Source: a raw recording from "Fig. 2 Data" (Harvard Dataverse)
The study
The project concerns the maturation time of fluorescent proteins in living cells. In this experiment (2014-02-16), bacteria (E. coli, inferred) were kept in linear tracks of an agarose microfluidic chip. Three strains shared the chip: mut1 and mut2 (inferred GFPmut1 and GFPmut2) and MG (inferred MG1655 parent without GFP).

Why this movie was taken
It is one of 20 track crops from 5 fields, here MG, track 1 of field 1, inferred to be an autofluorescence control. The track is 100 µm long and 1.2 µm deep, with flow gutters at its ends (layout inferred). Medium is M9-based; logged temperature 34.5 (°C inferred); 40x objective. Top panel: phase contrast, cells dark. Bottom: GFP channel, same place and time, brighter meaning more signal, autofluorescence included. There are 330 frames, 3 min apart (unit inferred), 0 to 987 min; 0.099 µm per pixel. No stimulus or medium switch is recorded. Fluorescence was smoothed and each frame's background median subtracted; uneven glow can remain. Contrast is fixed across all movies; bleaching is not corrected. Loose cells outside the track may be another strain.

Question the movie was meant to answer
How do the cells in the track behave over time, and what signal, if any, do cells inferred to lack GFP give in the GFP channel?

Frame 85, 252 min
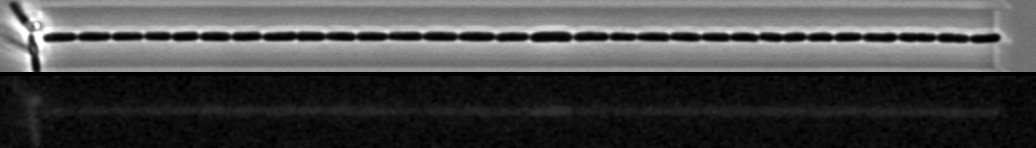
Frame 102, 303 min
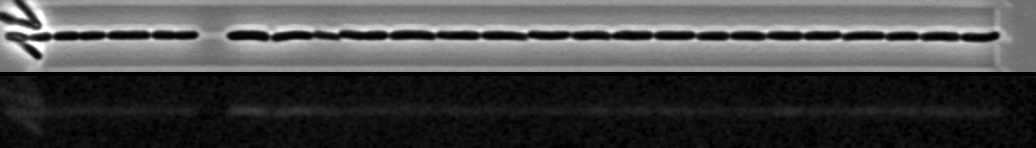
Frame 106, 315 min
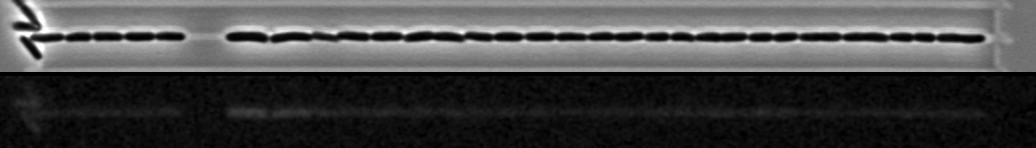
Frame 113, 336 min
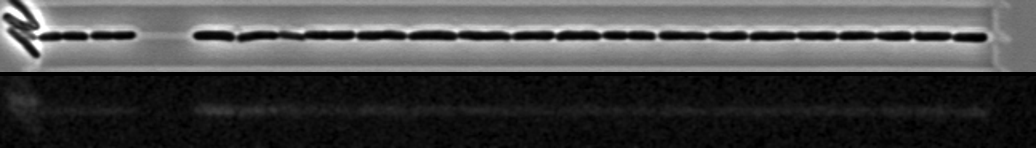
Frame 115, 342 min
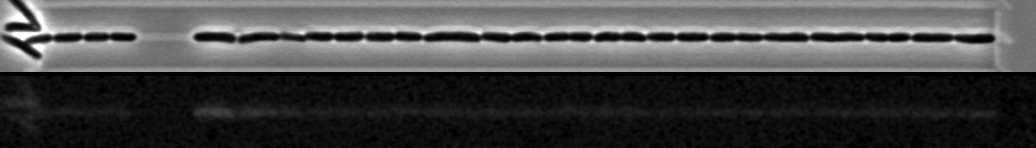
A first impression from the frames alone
One late division is followed by staggered arrest of all traced descendants while flanking rods keep growing. Seen in frames, with tracking from the notes: a rod undivided after its neighbours had split reaches about 6 µm and divides by 225 min. One daughter widens from about 234-240 min and stops elongating near 258 min. Its sister grows faster, divides by 240 min, and only then do both of its daughters stop, by about 267 min. Rods on both sides divide by 270 min. Inference: the defect was probably present in the mother and expressed with different delays in the two branches, including one more completed division. Possible causes include inherited DNA, envelope or protein damage, a toxin-antitoxin event or a prophage. In a one-row track kin are also neighbours, so a contact-borne or very local cause is not excluded.

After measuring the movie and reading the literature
All three offspring of one bacterium stop growing
In a single-file row of growing bacteria, one cell divided late and long, and all three of its descendants stopped growing within about ten minutes of each other while the rods touching them kept growing and dividing; this was seen once, and its cause is untested.

The test that would settle the cause cannot be run: there is one clade event, no reporter, and in a single row kin are also neighbours.

What is seen. A rod in the MG control, born at 183 min, elongated normally (0.062 per frame) but divided only at 225-228 min, at 6.5 µm; its sister had divided about 15 min earlier at 5.4 µm. It is the only one of 119 cycles to frame 100 both that long and that late. Its left daughter, A, was slow and slightly wide from birth, swelled to 0.90 µm and stopped at 258 min. Its right daughter grew at full speed and divided at 243-246 min, not 240, into B and C. C stopped at 258 min; B slowed then and stopped at about 267 min. So the stops are nearly simultaneous; "staggered" fits the growth histories better than the stop times.

In the same window 3 of 3 descendants arrested and 0 of 48 other cells did, contact rods included. The arrested cells formed a plug that faded over hours. None of 88 overlapping growth measurements within 1-4 µm of it was near zero, although that band grew a little slower than the next (0.055 against 0.067).

A's autofluorescence rose to about 1.5 times normal; then A and B, but not C or the contacts, dimmed for 9-12 min and recovered. A redox failure is a guess: reduced flavins are dark, but the fluorophore was not identified.

Against an inherited defect: the right daughter grew faster than average; A and C stopped in one frame; the three cells differ in width and fluorescence; 31 long-dividing mothers in five other movies gave 38 followed daughters with no arrest; and 5.2% of random adjacent triples would be a whole 42-min clade. No other movie (0 of 5) shows an arrested clade; one shows a single arrested rod whose sister became a filament. I hold the inherited-defect reading at about 0.70 and a local hit at 0.22.

Could processing have made it? Frames are single images, not projections or averages. Enlargement, smoothing and one background value per frame cannot stop three cells or dim two. The crop hides anything outside the track. B and C tilt and overlap after frame 90, so C's later shortening to about 2.2 µm is unreliable; its plateau in frames 87-89 precedes visible tilt. C tilted without dimming and A dimmed without obvious tilt.

Nearest precedent opened: synchronous sibling death in unstressed fission yeast, then streptomycin-treated E. coli sub-lineages. The source paper could not be opened.

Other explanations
1) Very local or contact-borne hit at about 255-267 min (0.22). For: A and C stop and B slows together; kin are contiguous; 55 of 1,057 random adjacent triples (5.2%) are an entire 42-min clade, so coincidence is possible. Against: the row moved about 25 px (2.5 µm) per frame, so a fixed spot would sweep many cells; contact rods grew on; A was slow and M delayed earlier.
2) Compression or poor feeding at the blocked right end, near M's birthplace at x about 875 (0.04). For: cells in that end grew slower (0.056 at x 850-950, 0.044 beyond 950). Against: M grew at 0.062, rods between her and the end continued dividing, and arrest came far away.
3) Tracking or segmentation error (0.03). Two trackings and the eye agree. The C/right-neighbour border is weak after frame 90 and was read by hand; the second tracker merged them there.
4) Phage or prophage (0.01). No lysis of the three; they lose contrast over hours.
5) Focus, bleaching or light damage: would not pick one clade (below 0.01).

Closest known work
Nearest: PMC5478097 (opened by passages). Fission yeast in constant medium: siblings die synchronously even when separated while surrounding cells divide, about 80% of deaths are swollen, divisions occur a few times after onset, and the authors infer a trigger in the common ancestor. Same pattern and logic. Differs: organism; only 1 of 3 cells swells here.
PMC3527273 (opened by passages): E. coli under low streptomycin; a sub-lineage slows, then all descendants arrest and lose phase contrast, up to 3 generations later. Same organism and fate; differs in being drug-induced and in microcolonies.
PMC10899753 (opened by passages): plasmid loss with toxin-antitoxin systems gives filamentation, arrest and death in descendants; engineered, and no plasmid is recorded for this strain.
PMC6092379 (opened by passages): bactericidal stress raises green flavin autofluorescence in E. coli, oxidised flavin being the fluorescent form; fits A's rise. No transient dip in single cells in the passages read.
PMC6959608 (not opened; abstract): repair of double-strand breaks delays E. coli division; relevant to M only.
Left as new: one undrugged E. coli instance, and the brief autofluorescence dip in 2 of 3 arrested cells.

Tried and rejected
- First tracker misaligned many frame pairs (cost about 50); replaced, then rerun with other limits.
- Arrest list in the other movies: 6 of 7 flagged tracks are slow or small-born cells still elongating; 1 kept. Small slow sister pairs do occur there, without arrest.
- Flagged tracks after frame 100 in the main movie lie at the plug or track mouth and were judged segmentation cases by position, not one by one. One further slow daughter of a long mother in the main movie (2 of 38 followed, counting A) was not examined.
- Gap left of A as a lysed cousin: the neighbour moved away; dropped.
- Dip as background artefact: off-track background flat, contacts normal; rejected as illumination.
- Long division as a predictor of arrest: came out against.
- Width and autofluorescence script stopped with an error after frame 101, so those series end there.

